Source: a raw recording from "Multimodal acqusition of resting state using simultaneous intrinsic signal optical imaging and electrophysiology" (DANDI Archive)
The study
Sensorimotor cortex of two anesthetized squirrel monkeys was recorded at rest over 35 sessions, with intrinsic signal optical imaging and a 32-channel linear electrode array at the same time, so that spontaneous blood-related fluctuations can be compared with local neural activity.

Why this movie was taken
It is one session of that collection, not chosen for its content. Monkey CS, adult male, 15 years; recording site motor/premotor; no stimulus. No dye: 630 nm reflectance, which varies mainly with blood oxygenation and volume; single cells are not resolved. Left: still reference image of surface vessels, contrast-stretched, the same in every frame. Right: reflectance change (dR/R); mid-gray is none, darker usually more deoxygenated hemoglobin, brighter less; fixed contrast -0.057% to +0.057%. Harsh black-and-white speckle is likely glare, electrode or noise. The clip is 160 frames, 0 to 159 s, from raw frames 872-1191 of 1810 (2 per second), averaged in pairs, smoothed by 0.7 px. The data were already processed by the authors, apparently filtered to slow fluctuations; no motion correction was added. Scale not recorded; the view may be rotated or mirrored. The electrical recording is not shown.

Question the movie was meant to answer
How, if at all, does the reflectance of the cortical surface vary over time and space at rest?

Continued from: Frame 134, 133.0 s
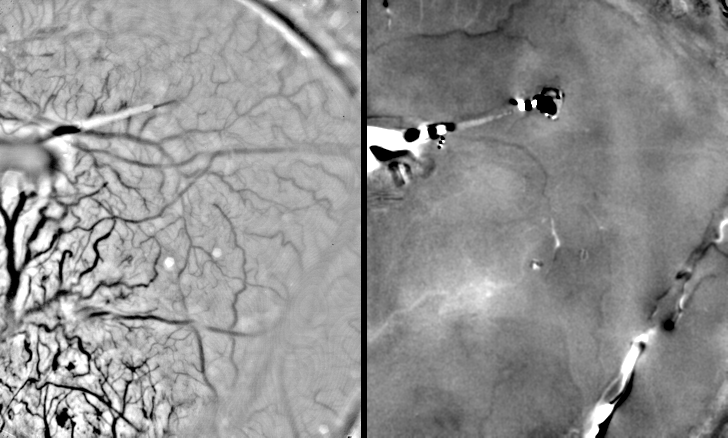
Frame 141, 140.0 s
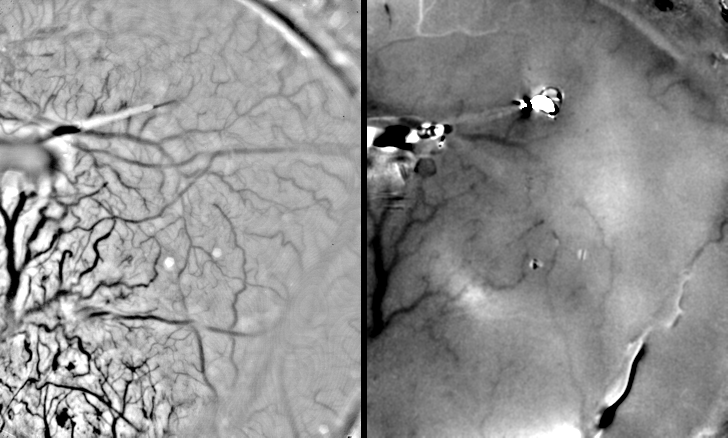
Absorbing blood or deoxyhemoglobin fills the vessel tree below the shaft, large vessels first. The trunk darkens by 136 s, its converging branches follow about 3 s later, and finer twigs stand out by 139 to 140 s, while the tissue between them dims only moderately. This trunk-to-twig order reverses the washout near 50 s, so these probable veins are not simply passing on a change from their capillary beds. Venous distension, through slower outflow or more inflow upstream, is plausible; less-oxygenated blood from elsewhere could add to it.

The washed-out unit stays bright but shrinks as its branch flips from bright to dark, so my reading of that branch as simply draining its surplus looks wrong.

Elsewhere the sign is opposite: cortex beyond the tip brightens, and the long vessel across the shaft turns from dark to bright by 138 s as its tissue clears. The filling is therefore local, although removal of the shared signal could exaggerate the contrast and prevents any test of a systemic part. The thin branch's bright bend shortens and disappears. Electrode glare flips and may sharpen some contrasts, but the dark tree lacks paired relief.

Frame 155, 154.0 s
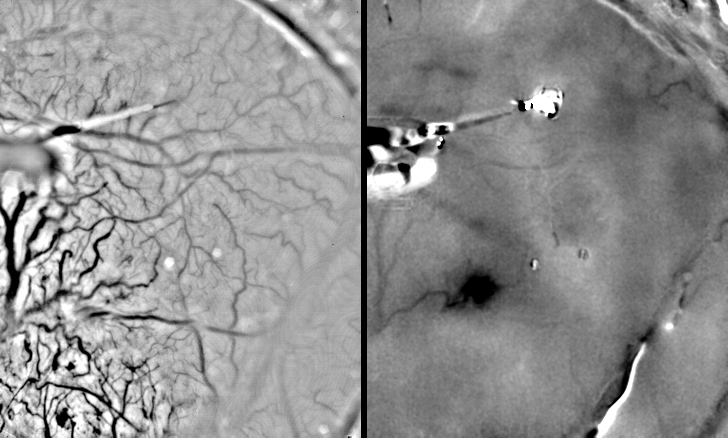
Absorbing blood or deoxyhemoglobin moves from the vessel tree into the capillary territory below the shaft, then collects in one small unit. The tissue darkens to about 145 s after its trunk and twigs, then both begin to clear from 146 s, so the venous distension proposed at 140 s was brief.

The washed-out unit loses most of its brightness by 144 s, leaving a small bright remnant at its edge. A knotted dark spot appears on its branch by 149 s and by 152 s fills the unit, with fine processes radiating outward, while the surrounding tissue brightens. This resembles small vessels converging on a penetrating vein. Oxygen use exceeding supply, or local blood pooling, could cause it; filtering may exaggerate the swing from bright to dark.

By 154 s the branch stays dark mainly between the focus and the trunk, while its far end clears. That revives the drainage reading I rejected at 140 s.

Beyond the tip, cortex gives up its oxygenated surplus and darkens in patches. The transverse vessels' paired relief and the marginal vessel's flip from dark to bright suggest slight movement, but cannot easily explain the focus.

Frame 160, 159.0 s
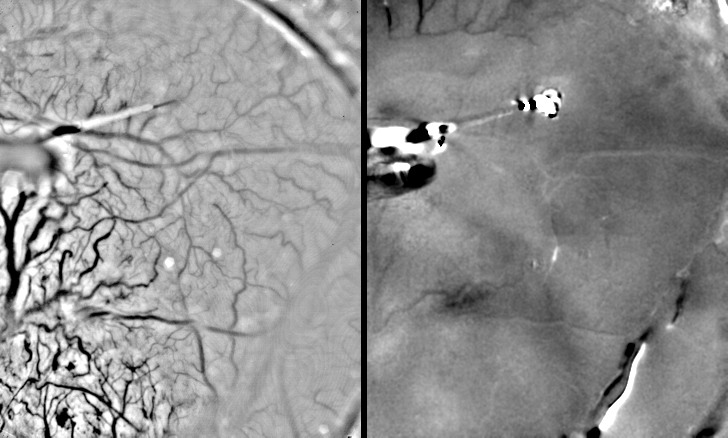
The small unit below the shaft clears its absorbing blood or deoxyhemoglobin, slowly until 156 s and then quickly, leaving a faint smudge by 159 s. As the dense core thins, a mesh of fine vessels shows inside it, and the branch toward the trunk stays traceably dark. That persistence supports a draining vein, with renewed inflow or relieved pooling probably clearing the capillary bed first. No bright overshoot has appeared, unlike at 44 and 115 s.

Beyond the tip, the tissue darkens more evenly while the long vessel crossing it turns bright from 157 s, along with its fine branches near the thin branch. Opposite signs in vessel and tissue suggest a narrowing arteriole starving its bed, or a vein still carrying earlier, better-oxygenated blood. The thin branch's bend flips from dark to bright by 158 s. Across the shaft, marginal vessels darken strongly from 157 s, but electrode glare reverses simultaneously, so slight movement may contribute to these vessel changes.

At rest, then, blood content shifts by small territory and vessel, without a steady rhythm.

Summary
Cortical neurons and glia use oxygen continuously, and arterioles adjust inflow while surface veins collect the blood. At 630 nm the movie follows the resulting deoxyhemoglobin and blood volume. Tissue below the shaft was dark at 0 s, bright by 8 s and dark again by 20 s, while cortex beyond the tip often did the opposite. By 27 s the dark state had contracted to a compact unit. That unit deepened to about 36 s and was bright by 44 s; it was bright again at 63 s, repeated the dark build-up and bright overshoot at 106 to 115 s, then darkened at 152 s and was clearing at 159 s without an overshoot. Local inflow lagging behind oxygen use, or local pooling, could explain this, though slow-band filtering may add to the overshoots.

Vessels and tissue had no single order. Near 50 s the washout passed from tissue to trunk, as in venous drainage, but at 136 to 140 s the trunk darkened before its twigs. Across the shaft, vessels led tissue by one to two seconds at 35, 72 and 116 s, and swung largely on their own schedule.

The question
Partly answered. Resting reflectance varies over seconds to tens of seconds, by small fractions of a percent, and unevenly: by broad territory, compact unit and individual vessel. The frame at 27 s shows a compact dark unit, 79 s a bright center between dark margins, 115 s the same unit bright with bright vessels across the shaft, and 159 s the unit fading from dark and those vessels reversed. The whole-field average stays almost flat, so a shared, systemic component was probably removed in processing: the movie cannot show how large it was, and part of the opposition between territories may come from its removal (PMC5489207). The compact unit and the vessel patterns are too local to be explained that way. I saw no steady rhythm, but the signal is confined to about 0.01 to 0.08 Hz, which sets the timing scale and would hide faster vasomotion. Slight movement, strongest near 36, 64 and 148 s, glare and smooth optical bands limit the vessel and margin readings. Without the electrical recording, the movie cannot show whether neural activity drives any of it.

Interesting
1. One compact unit below the shaft repeatedly concentrates and loses absorbing blood (dark near 36, 88, 107 and 152 s; bright near 49, 63, 118 and 128 s), with fine processes radiating from it. In another session from the same animal, with the electrode placed elsewhere, the same spot of cortex also swings between dark and bright, so it is a lasting local feature and not a product of this electrode position. It may be the bed of a penetrating vessel with unstable supply. I am confident that it recurs, but unsure of the cause. Two-wavelength imaging and laser speckle would separate oxygenation, volume and flow; array contacts placed there would test for neural drive.

2. The thin branch carries opposite signs in adjoining stretches, and the boundary moves toward the shaft, taking about 13 s from the stretch below the bend to the stretch near the shaft between 78 and 91 s and repeating this direction after 103 s. The change is even across the vessel, unlike movement. This could be travelling arteriolar tone or an oxygenation front. My confidence in the travel is moderate: the other session also shows opposite stretches, but not the same consistent travel. Two-photon diameter measurements with oxygen imaging would test it.

3. The vessel tree below the shaft filled trunk first at 136 to 140 s, about 3 s ahead of its branches and opposite to the washout near 50 s. Venous distension from slowed outflow is possible; I am fairly sure of the order, less of the mechanism. Venous diameter and flow, recorded with breathing and blood pressure, would test it.

